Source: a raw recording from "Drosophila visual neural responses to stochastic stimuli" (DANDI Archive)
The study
The authors image neurons of the motion-detection circuit in the optic lobe of living fruit flies by two-photon microscopy while the flies view visual stimuli. They alter ion channel expression in single cell types to ask how input timing sets the speed tuning of direction-selective T4 (light edges) and T5 (dark edges) cells.

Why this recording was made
It is one of many, across control and manipulated flies. This female is, going by its label, a genetic control: Tm3 driver without manipulation (T4T5_GC6f_Tm3). T4 and T5 express GCaMP6f, brighter when calcium rises (excitation 930 nm). Left panel: fluorescence, fixed contrast. Right panel: same field as dF/F against each pixel's 25th percentile in the clip, from -54.1% (black) to +580.9% (white), so no change is dark grey; dim pixels damped. The clip covers the first 780 of 12762 raw frames, 4 averaged per frame: 195 frames, 0 to 59.69 s, about 0.31 s apart (assuming 13 Hz; a series header says 3 Hz). 1 px smoothing, enlarged 2x. Stored frames appear already motion-corrected, so jumps or black margins may remain; bleaching is uncorrected. Stripes or uniform flicker are probably stray stimulus light. The stimulus shown, its times and the scale are not recorded; orientation may be rotated or mirrored. The clip was not chosen for its content.

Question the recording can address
Does T4/T5 calcium fluorescence change during this minute, and if so where, when and for how long?

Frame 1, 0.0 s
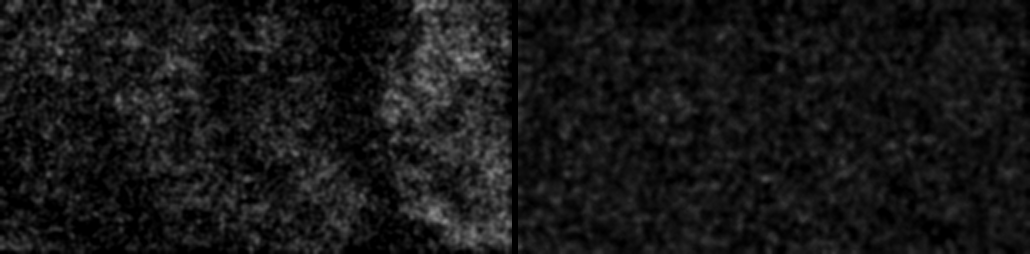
T4 and T5 cells are the fly's first strongly direction-selective neurons. From other work, T4 dendrites in the medulla compare signals about light edges, with Tm3 among their fast excitatory inputs, while T5 dendrites in the lobula do the same for dark edges. Both send axons to the lobula plate, where terminals sort into four layers by preferred direction. When inputs from neighbouring points in the eye arrive in the right order, the cell depolarises, voltage-gated channels open and calcium enters, so GCaMP6f brightens. The study asks how input timing sets the speed these cells prefer; this fly carries the Tm3 driver without manipulation, so its responses should represent near-normal circuitry.

At the start, T4/T5 neurites hold resting calcium. Their baseline fluorescence is densest in one neuropil region along one side of the field, separated by a dim gap from a broader, fainter, patchy region. These are probably different neuropils or layers with different densities of T4/T5 processes, but I cannot name them from this frame. Resting brightness also reflects indicator amount, so the denser region need not be more active. The dF/F map is near baseline throughout, and its scattered flecks, enlarged in the close-up, look like photon noise rather than a response of identifiable terminals.

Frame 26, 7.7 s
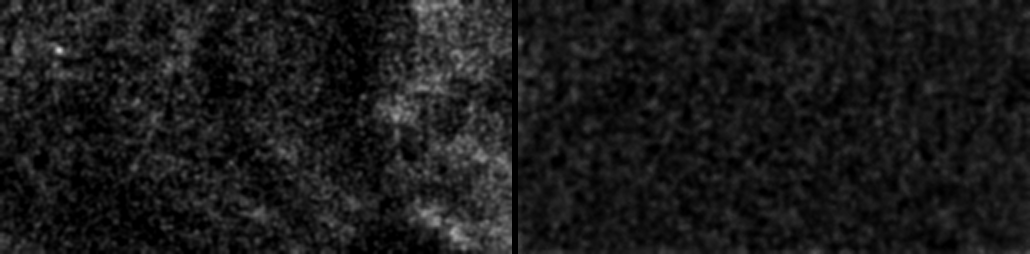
T4 and T5 cells stay near resting calcium over these 7.7 s, with no region brightening together or holding a rise in dF/F above the flicker between frames. Either no effective motion crossed the part of the eye these cells view, or their responses were too small or brief to detect. In other work, GCaMP6f signals fade within about a second, so a short transient could also fall between the sampled moments.

The dense neuropil looks clumpier now, but its brightest clumps, near its border with the dim gap, recur in about the same places without a matching dF/F rise. They are therefore probably bundles of neurites or terminals rich in indicator, rather than newly active cells. The tissue also shifts slightly, as the changing margin left by motion correction shows, and this can alter the texture without any calcium change.

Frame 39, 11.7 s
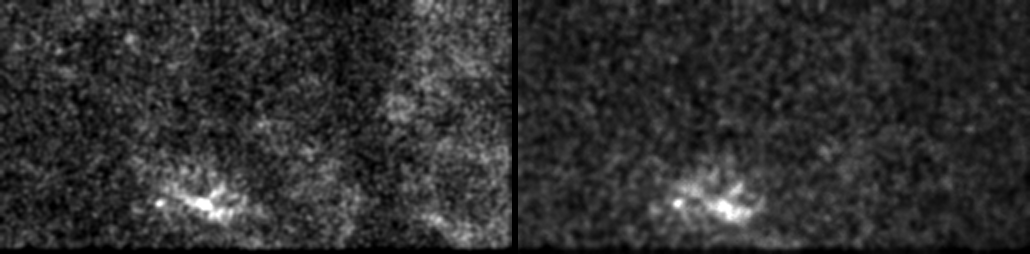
T4/T5 neurites have begun the first strong calcium response in this recording. It entered at the field margin at 11.4 s, and by 11.7 s a group of branched processes in the fainter, patchy region approaches the top of the dF/F scale, a several-fold rise from baseline at 11.1 s. Neighbouring structures keep their positions, so tissue movement does not explain it. The bright core and weaker fringe are probably neurites of one or a few neighbouring cells, and whether their calcium has peaked is not yet clear.

Weaker, brief rises came first. A process at the margin farthest from the dense neuropil brightened at 8.0 s, small processes near it followed until about 10 s, and a loose patch beside the dim gap rose from 8.9 to 10.5 s, its brightest part shifting away from the gap. These were probably other T4/T5 processes viewing other points in space.

Since about 7.7 s a background has also grown, adding as much signal to the dim gap as to the neuropils. It is therefore probably stimulus light reaching the detector, not calcium. A steadily brightening screen fits a light edge sweeping across it, which in other work excites T4 rather than T5 (PMC5582866), so this response is probably T4 activity driven by the edge. The dense neuropil shows no clear rise.

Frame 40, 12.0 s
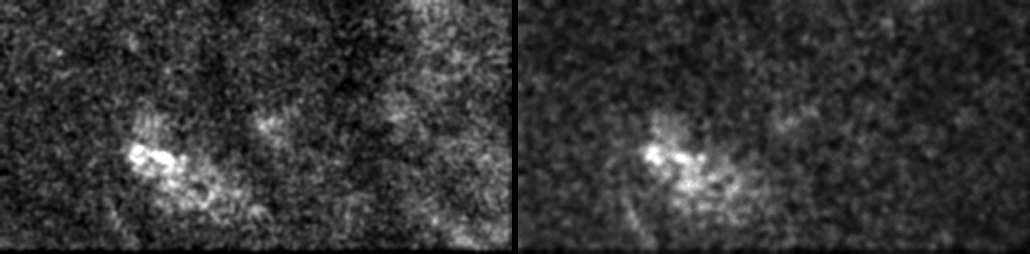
The calcium response is passing to neighbouring T4/T5 neurites. By 12.0 s the brightest processes lie next to the 11.7 s core, farther from the dense neuropil. That core has dropped to a diffuse, intermediate level, so its calcium was already falling within about 0.3 s, which fits the fast decay of GCaMP6f in other work. The dense neuropil keeps its place and the active branches have a new shape, so tissue drift does not readily explain the shift.

Since neighbouring T4/T5 cells view neighbouring points in space, an edge sweeping across the eye would probably excite them in this sequence, leaving older responses to fade behind the newest. Two frames cannot exclude spontaneous firing of separate cells. A thin process beside the patch has also brightened, probably a neurite of an active cell, and a weaker patch has appeared between the response and the dense neuropil, with only a modest dF/F rise so far.

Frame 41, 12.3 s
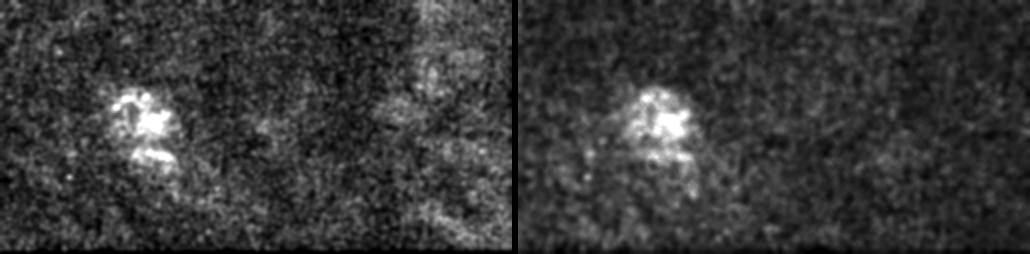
The calcium response has advanced another step through neighbouring T4/T5 neurites, which supports a moving source of excitation over unrelated spontaneous firing. The strongest dF/F is now in processes that were only a faint fringe at 12.0 s, so these cells were probably already starting to take up calcium. Behind them, the brightest 12.0 s processes persist as a narrow, weaker band in the same place, which rules out tissue drift as the cause of the shift. The 11.7 s core is close to baseline, so its transient lasted well under a second at this sampling.

Three successive frames thus show a rising front, an intermediate band and a recovering tail. An edge or object crossing the retinotopic map could produce this, although the unrecorded stimulus leaves its identity and timing unknown. The thin side process and the weak patch nearer the dense neuropil have faded, so both were brief. The dense neuropil still shows no clear response.

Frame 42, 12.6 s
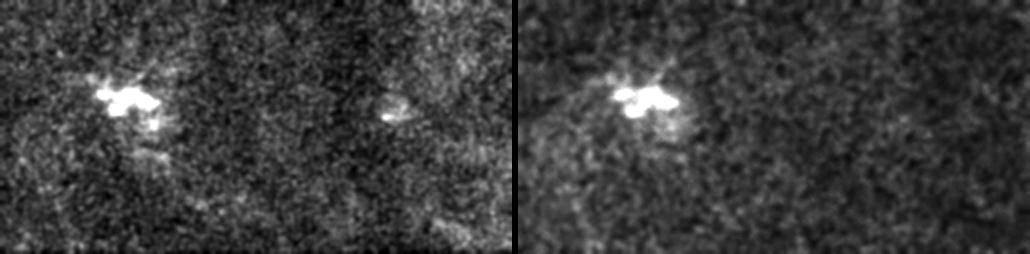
The calcium response has moved on again, for a fourth successive frame, to T4/T5 neurites still farther from the dense neuropil. The processes now beyond the top of the dF/F scale occupy much of the upper arc that was only moderately bright at 12.3 s, so these cells were probably already being depolarised as the front approached. The 12.3 s core has fallen to an intermediate haze and the older narrow band is much weaker. The first group was strongly active for about one frame and most later sites for two, roughly 0.3 to 0.6 s, consistent with brief excitation and fast GCaMP6f decay.

This ordered relay strengthens the case for a moving stimulus crossing the retinotopic map, and the background of stimulus light is still climbing, as a spreading light edge would predict. A thin process running away from the new front has brightened, probably a neurite of an active cell.

The clump at the edge of the dense neuropil has also brightened abruptly in raw fluorescence, well above its level over the preceding seconds and without moving. This is probably a real but modest calcium rise; against the clump's bright baseline it makes only a small fractional change, easily lost in the flicker of the dF/F map.

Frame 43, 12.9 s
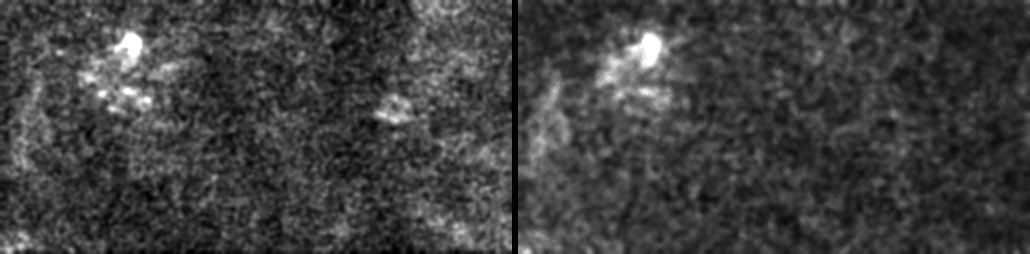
The calcium response has passed to a fifth group of T4/T5 neurites, but this step runs roughly parallel to the edge of the dense neuropil rather than away from it. The new focus is compact, about as wide as one or two terminals, and exceeds the dF/F scale. A weaker arm beside it overlaps the faint fringe seen at 12.6 s, so those processes were probably already gaining calcium as the excitation approached. The 12.6 s core survives as small spots in their original places, showing calcium decay rather than tissue drift.

This still fits a feature moving across the retinotopic map, although the active area has narrowed, perhaps because fewer cells lie in this focal plane along its path.

At the field's edge beyond the active patch, a long, faint strand and a spot in the corner have also brightened modestly. These could be neurites of other cells starting to respond, but one frame cannot establish that. The border clump of the dense neuropil is still raised, though slightly less than at 12.6 s, so its response is already decaying; the rest of that neuropil shows no clear change.

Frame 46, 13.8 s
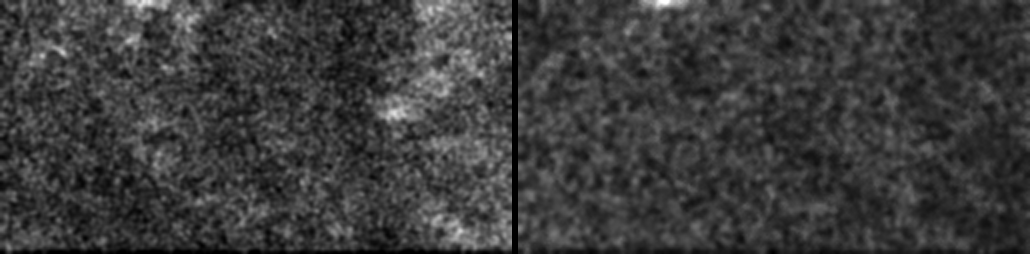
The travelling calcium response is leaving the imaged part of the T4/T5 array, and the cells behind it have recovered. The compact 12.9 s focus stayed strong at 13.2 s while a new group lit up beside it, at the edge of the field. The first focus faded to haze by 13.5 s, and by 13.8 s only a shrinking remnant of the edge group exceeds the dF/F scale. These last groups stayed bright for two to three frames, slightly longer than most earlier groups, perhaps through stronger or repeated excitation or several overlapping cells.

The long strand was a real response: it remained raised through 13.5 s, its brightest part shifting the same way as the main front, and is now almost at baseline. This shared direction suits one moving feature exciting two sets of processes. The background of stimulus light stopped climbing at about 13.2 s, so the screen had probably finished brightening just as the last cells in view responded.

The whole sequence has lasted about 2.4 s. In the dense neuropil, the border clump's modest rise has been fading since 12.6 s and no other part has clearly responded.

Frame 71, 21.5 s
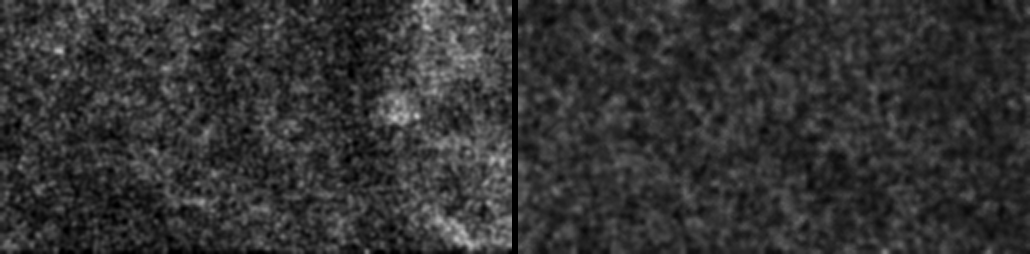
The T4/T5 neurites have returned to resting calcium and stayed there throughout these 7.7 s. The last active group, at the field's edge, still exceeded the dF/F scale at 13.8 s but was close to the surrounding level by 14.2 to 14.5 s, so its calcium was cleared within about 0.7 s, probably by pumps and exchangers once excitation ended. No processes along the earlier path show a lasting after-response.

The dF/F map is uniformly brighter than at the start, but the added light is equal in the dim gap and the neuropils, so it is stimulus light rather than raised calcium. It held steady from about 13.2 s to 20.5 s, suggesting a bright screen on which nothing was moving, and has only just begun to fall. The silence therefore fits cells that respond to moving edges and not to steady brightness, rather than edges moving in a direction they do not prefer.

The dense neuropil keeps its bright clumps. They look less active in the dF/F map only because the same added light is a smaller fraction of their higher baseline.

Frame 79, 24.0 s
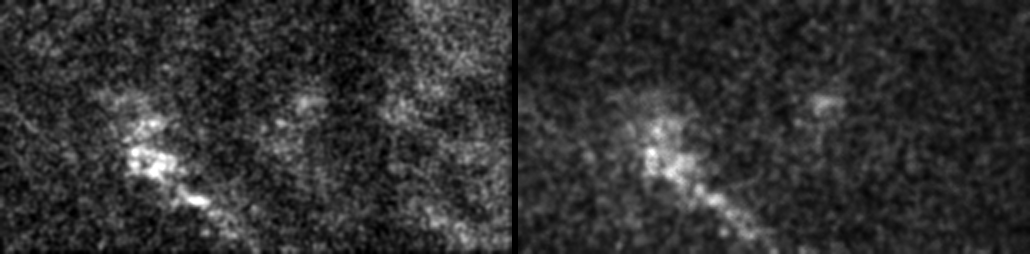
A second calcium response has begun in the T4/T5 neurites of the fainter region, about 12 s after the first. It entered at the field margin at 23.4 s, and by 23.7 s an oblique row of processes leading inward from there had brightened several-fold. These sites largely repeat those of the first sweep, so the same processes, or close neighbours in the same layer, are probably responding again.

By 24.0 s the end of the row at the field margin has weakened, while calcium has risen at the opposite end and in a hazier cluster beyond it. The excitation is therefore moving through neighbouring cells from the same margin and in the same direction as before. Spots persist along the row in their old places, so tissue drift is not the cause.

This time the background of stimulus light has been falling since about 20.5 s, which suggests a dark edge crossing the screen and hence T5 cells, where the first sweep was probably T4. In other work T4 and T5 cells with the same preferred direction end in the same lobula plate layer (PMC7069908), which would explain the shared path.

A small separate patch nearer the dense neuropil has also brightened modestly, possibly neurites in another layer. The dense neuropil itself remains near baseline.

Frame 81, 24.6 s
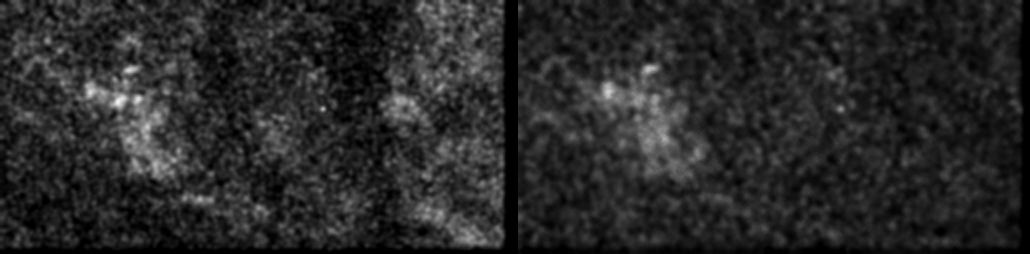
The second calcium response is now moving through the T4/T5 array, heading away from the dense neuropil as most of the first sweep did. By 24.3 s the row toward the field margin had nearly recovered, while the cluster that was hazy at 24.0 s had become the strongest site. By 24.6 s that cluster has itself faded to a broad, moderate haze, and small spots, possibly single terminals or neurite swellings, have brightened just beyond it. The haze keeps the cluster's place, so these cells are clearing calcium rather than drifting.

This order supports a moving edge or object exciting retinotopic neighbours, and the shared direction suits cells with a common preference, though the stimulus is unrecorded. The new front is weaker than the 24.3 s peak, perhaps because fewer cells are excited or their processes leave the focal plane.

The separate patch nearer the dense neuropil was brief, largely gone by 24.3 s. The dense neuropil's border clump stays bright without a dF/F rise.

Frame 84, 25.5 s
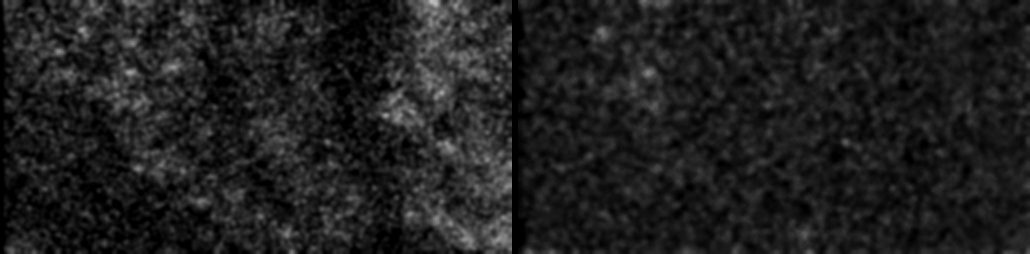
The second calcium response is dying out within the T4/T5 array rather than travelling on to the field's edge as the first sweep did. At 24.9 s the small spots beyond the older cluster stay bright in their places while the cluster's haze thins. By 25.2 s only a weak, curved process and scattered traces remain, and by 25.5 s the region is almost at baseline. The whole response has lasted just under 2 s, similar to the first.

The spots outlasting the haze suggests that these last neurites were excited later, or that their calcium cleared more slowly. The 24.6 s front was therefore close to the response's end. The excitation may have weakened, or its path may have continued in cells outside this focal plane; the unrecorded stimulus leaves this open.

A tiny flash in the dim gap at 24.9 s lasts one frame with no visible neurite around it, so it is probably detector noise. The dense neuropil remains at rest.

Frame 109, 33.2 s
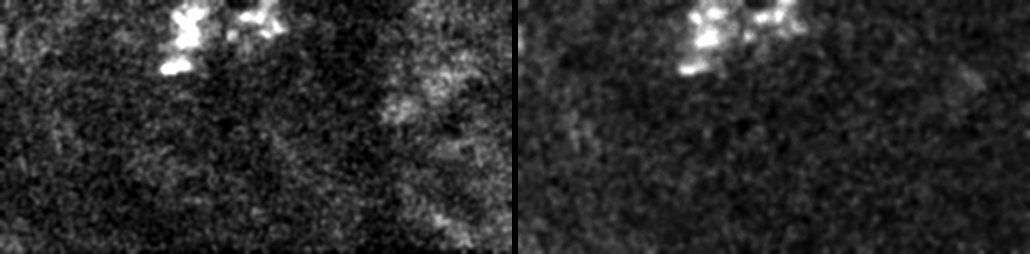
A third calcium response has begun in T4/T5 neurites of the fainter region, after more than 5 s at resting calcium. It entered faintly at the field margin at 32.6 s, where the first sweep had left, was strong there at 32.9 s, and by 33.2 s two adjacent clusters have brightened several-fold, with their strongest parts above the top of the dF/F scale. The active processes reach deeper into the field with each frame, so this sweep is entering from the opposite side to the first two. Compact bright knots within the clusters are probably terminals or neurite swellings of several neighbouring cells.

The background of stimulus light has been rising again since about 31.7 s. A light edge moving the other way across the screen, and so T4 cells preferring that direction, would fit.

The dense neuropil now contains a small patch with a modest rise, and processes on the far side of the faint region are slightly raised too. The dense patch stands well above its usual variation and was already faintly raised at 32.9 s, so it is probably a weak response to the same stimulus, made to look small in dF/F by its bright baseline.

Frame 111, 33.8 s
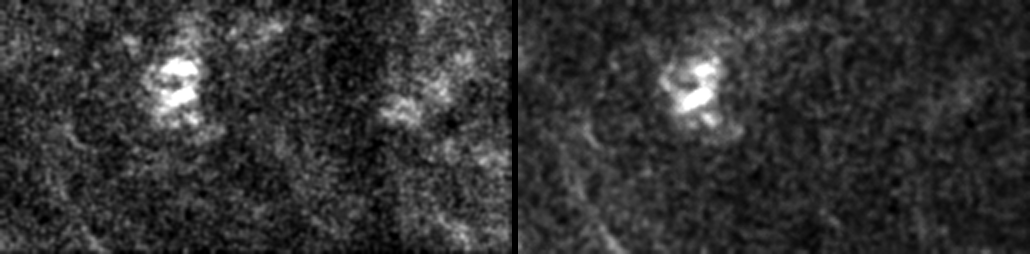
The third calcium response is travelling from the field margin into the T4/T5 array, roughly parallel to the border of the dense neuropil. By 33.5 s one of the two marginal clusters was fading to haze, while the other extended inward and gained a new knot. By 33.8 s its marginal part has nearly recovered, the knot has grown into an oblique band and weaker spots have appeared beyond it. A middle site stays bright in the same place for all three frames, so neighbouring cells are excited in overlapping sequence rather than the tissue drifting.

This course runs opposite to the first two sweeps along the field, and its sites lie mostly beside theirs, closer to the dense neuropil. In other work adjacent lobula plate layers hold T4/T5 terminals with opposite preferred directions (PMC8769539), so a neighbouring layer is probably responding to an edge moving the other way.

The far-side processes now look like a real response: their rise has persisted, shifted the same way and resolved into thin neurites and a long strand. The dense neuropil's patch has persisted too. It stayed raised for three frames and its centre moved toward the dim gap, in the same sense along the field as the main front, so a weak travelling response there is likely.

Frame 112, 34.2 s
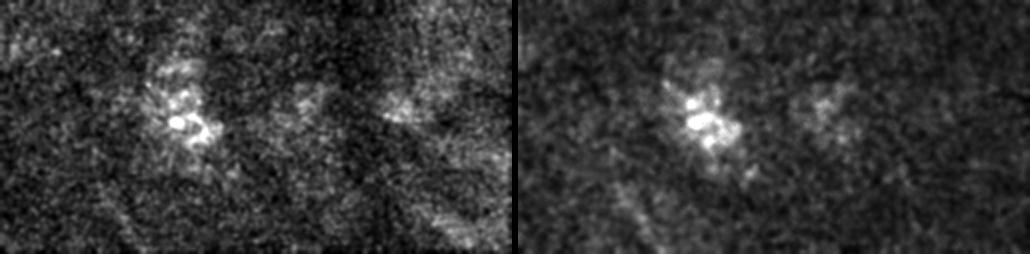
The third calcium response has advanced another step through the T4/T5 array, on the same course roughly parallel to the border of the dense neuropil. Neurites that formed a small knot and a faint fringe ahead of the oblique band at 33.8 s are now among the strongest, so they were probably already taking up calcium as excitation approached. Behind them, the marginal cluster has fallen to haze and the former band to separate spots. The dense neuropil's border clump has kept its place, so this is a relay between neighbouring cells rather than tissue drift.

A separate patch between this front and the dense neuropil has risen modestly, as such patches did in the first two sweeps. That recurrence suggests processes in another layer or cell set driven by the same unrecorded stimulus. On the far side, calcium is now raised in a strand next to the earlier one, which has faded, so this weaker response is also travelling.

In the dense neuropil the earlier patch is fading, and the strongest remaining rise lies at the border clump, the next structure along its course. The weak response there is therefore probably travelling as well, although it is too small to follow in the dF/F map.

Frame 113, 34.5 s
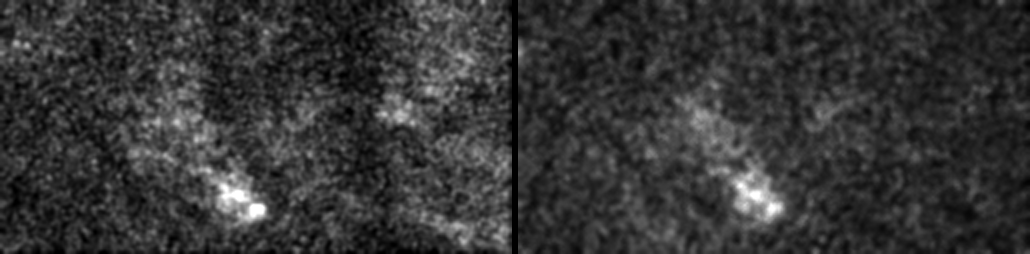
The third calcium response has passed to a new group of T4/T5 neurites farther along the array, now nearing the field edge opposite where it began. Its compact knots, probably terminals or swellings of several neighbouring cells, rose several-fold from near baseline in about 0.3 s. Only a weak spot at the group's near edge was already raised at 34.2 s, so most of these cells gave little detectable early signal.

The 34.2 s core has collapsed to haze, with a faint curved process left in place, showing calcium falling within those neurites rather than tissue drifting. The path now slants toward the dense neuropil, so my "roughly parallel" description was too simple. A moving feature exciting retinotopic neighbours still fits, though the stimulus is unrecorded.

The separate patch nearer the dense neuropil has faded to a trace and the far-side strand is almost at baseline, so both responses were brief. The dense neuropil shows no clear rise.

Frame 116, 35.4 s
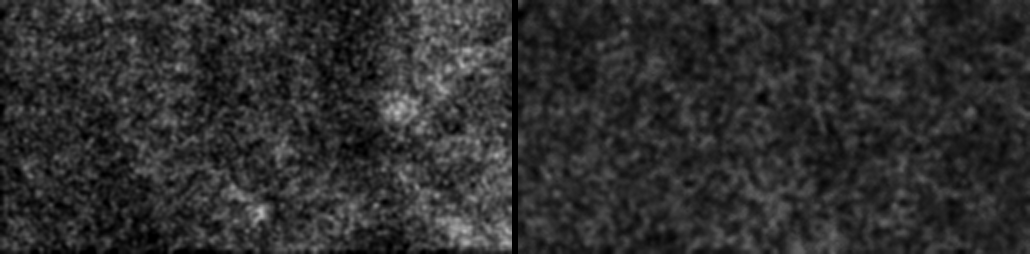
The third calcium response has peaked in its last group of T4/T5 neurites and is ending. By 34.8 s the knots seen at 34.5 s had merged into a short, saturated row, so these terminals or swellings were driven for at least two frames, probably by sustained or repeated excitation of several overlapping cells. By 35.1 s they had fallen to haze around one knot, and by 35.4 s the dF/F map was close to baseline. This near-complete clearance from beyond the scale within about 0.6 s suits fast GCaMP6f decay, if the assumed frame rate is right.

A small spot farther along the path, near the field edge, appeared at 34.8 s and was more distinct at 35.1 s as the row behind it faded, so excitation probably travelled on toward cells outside this view. The knot remains visible in raw fluorescence at about a fifth of its peak, probably residual calcium that the damped dF/F map hides. The dense neuropil's border clump is only slightly above its usual level. With nearly 3 s of visible activity since it entered at 32.6 s, this sweep lasted slightly longer than the first two.

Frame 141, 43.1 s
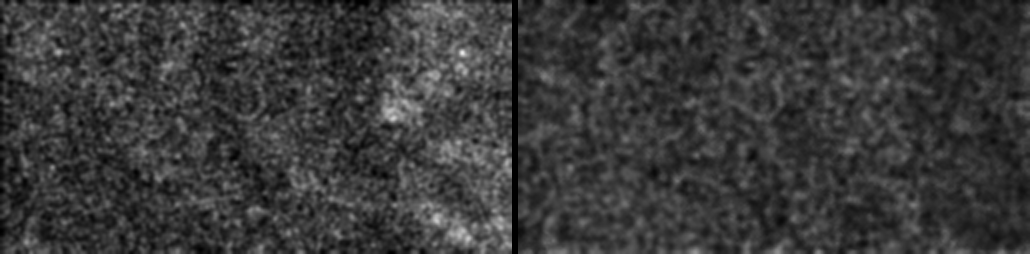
T4 and T5 neurites have returned to resting calcium and show no further response over these 7.7 s. No group in the fainter region rises above the flicker in dF/F at any time, and the sites of all three sweeps stay at baseline. The last trace of the third sweep, the knot still visible in raw fluorescence at 35.4 s, had faded by about 36.3 s as its residual calcium cleared.

The background of stimulus light went on climbing until about 38.5 s and then held steady. The edge was therefore probably still crossing other parts of the screen after it left the points these cells view, and nothing was moving once the screen was fully bright. The cells' silence fits local motion detectors that ignore steady brightness, as after the first sweep.

The dense neuropil's clumps keep their places and show no lasting rise. A bright point there at 43.1 s appears in one frame only, so it is probably noise.

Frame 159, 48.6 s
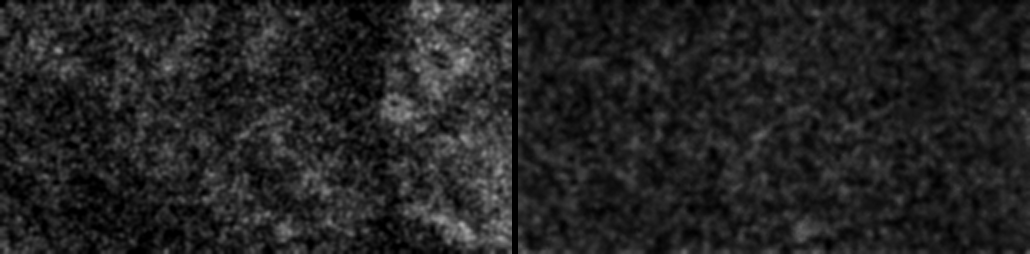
T4 and T5 neurites have produced a fourth calcium response, weaker than the others and again clearest in the fainter region. It entered as a single knot at the field margin at 45.2 s, the side where the third sweep began. Activity then passed inward at every frame: a compact patch of branches at 45.8 s, an oblique chain of knots, probably terminals of several neighbouring cells, peaking at 46.5 to 46.8 s, and processes at the opposite margin at 47.1 s. The crossing took about 2 s and ran opposite to the first two sweeps.

Almost all its sites had been active in the third sweep. The stimulus light that rose during that sweep has been falling since about 44.5 s, so this response is probably T5 cells following a dark edge in the direction that had excited T4. The shared path suits T4 and T5 cells of one preferred direction ending in the same layer.

By 47.7 s the chain was almost back to baseline. Calcium stayed modestly raised at its far end, by the field margin, through 48.6 s, suggesting late excitation or slower clearance there. A faint thin process seen only at 48.6 s is unproven. The dense neuropil shows no clear response.

The uniform darkening removes as much signal from the dim gap as from the neuropils, so it is falling stimulus light rather than bleaching or falling calcium.

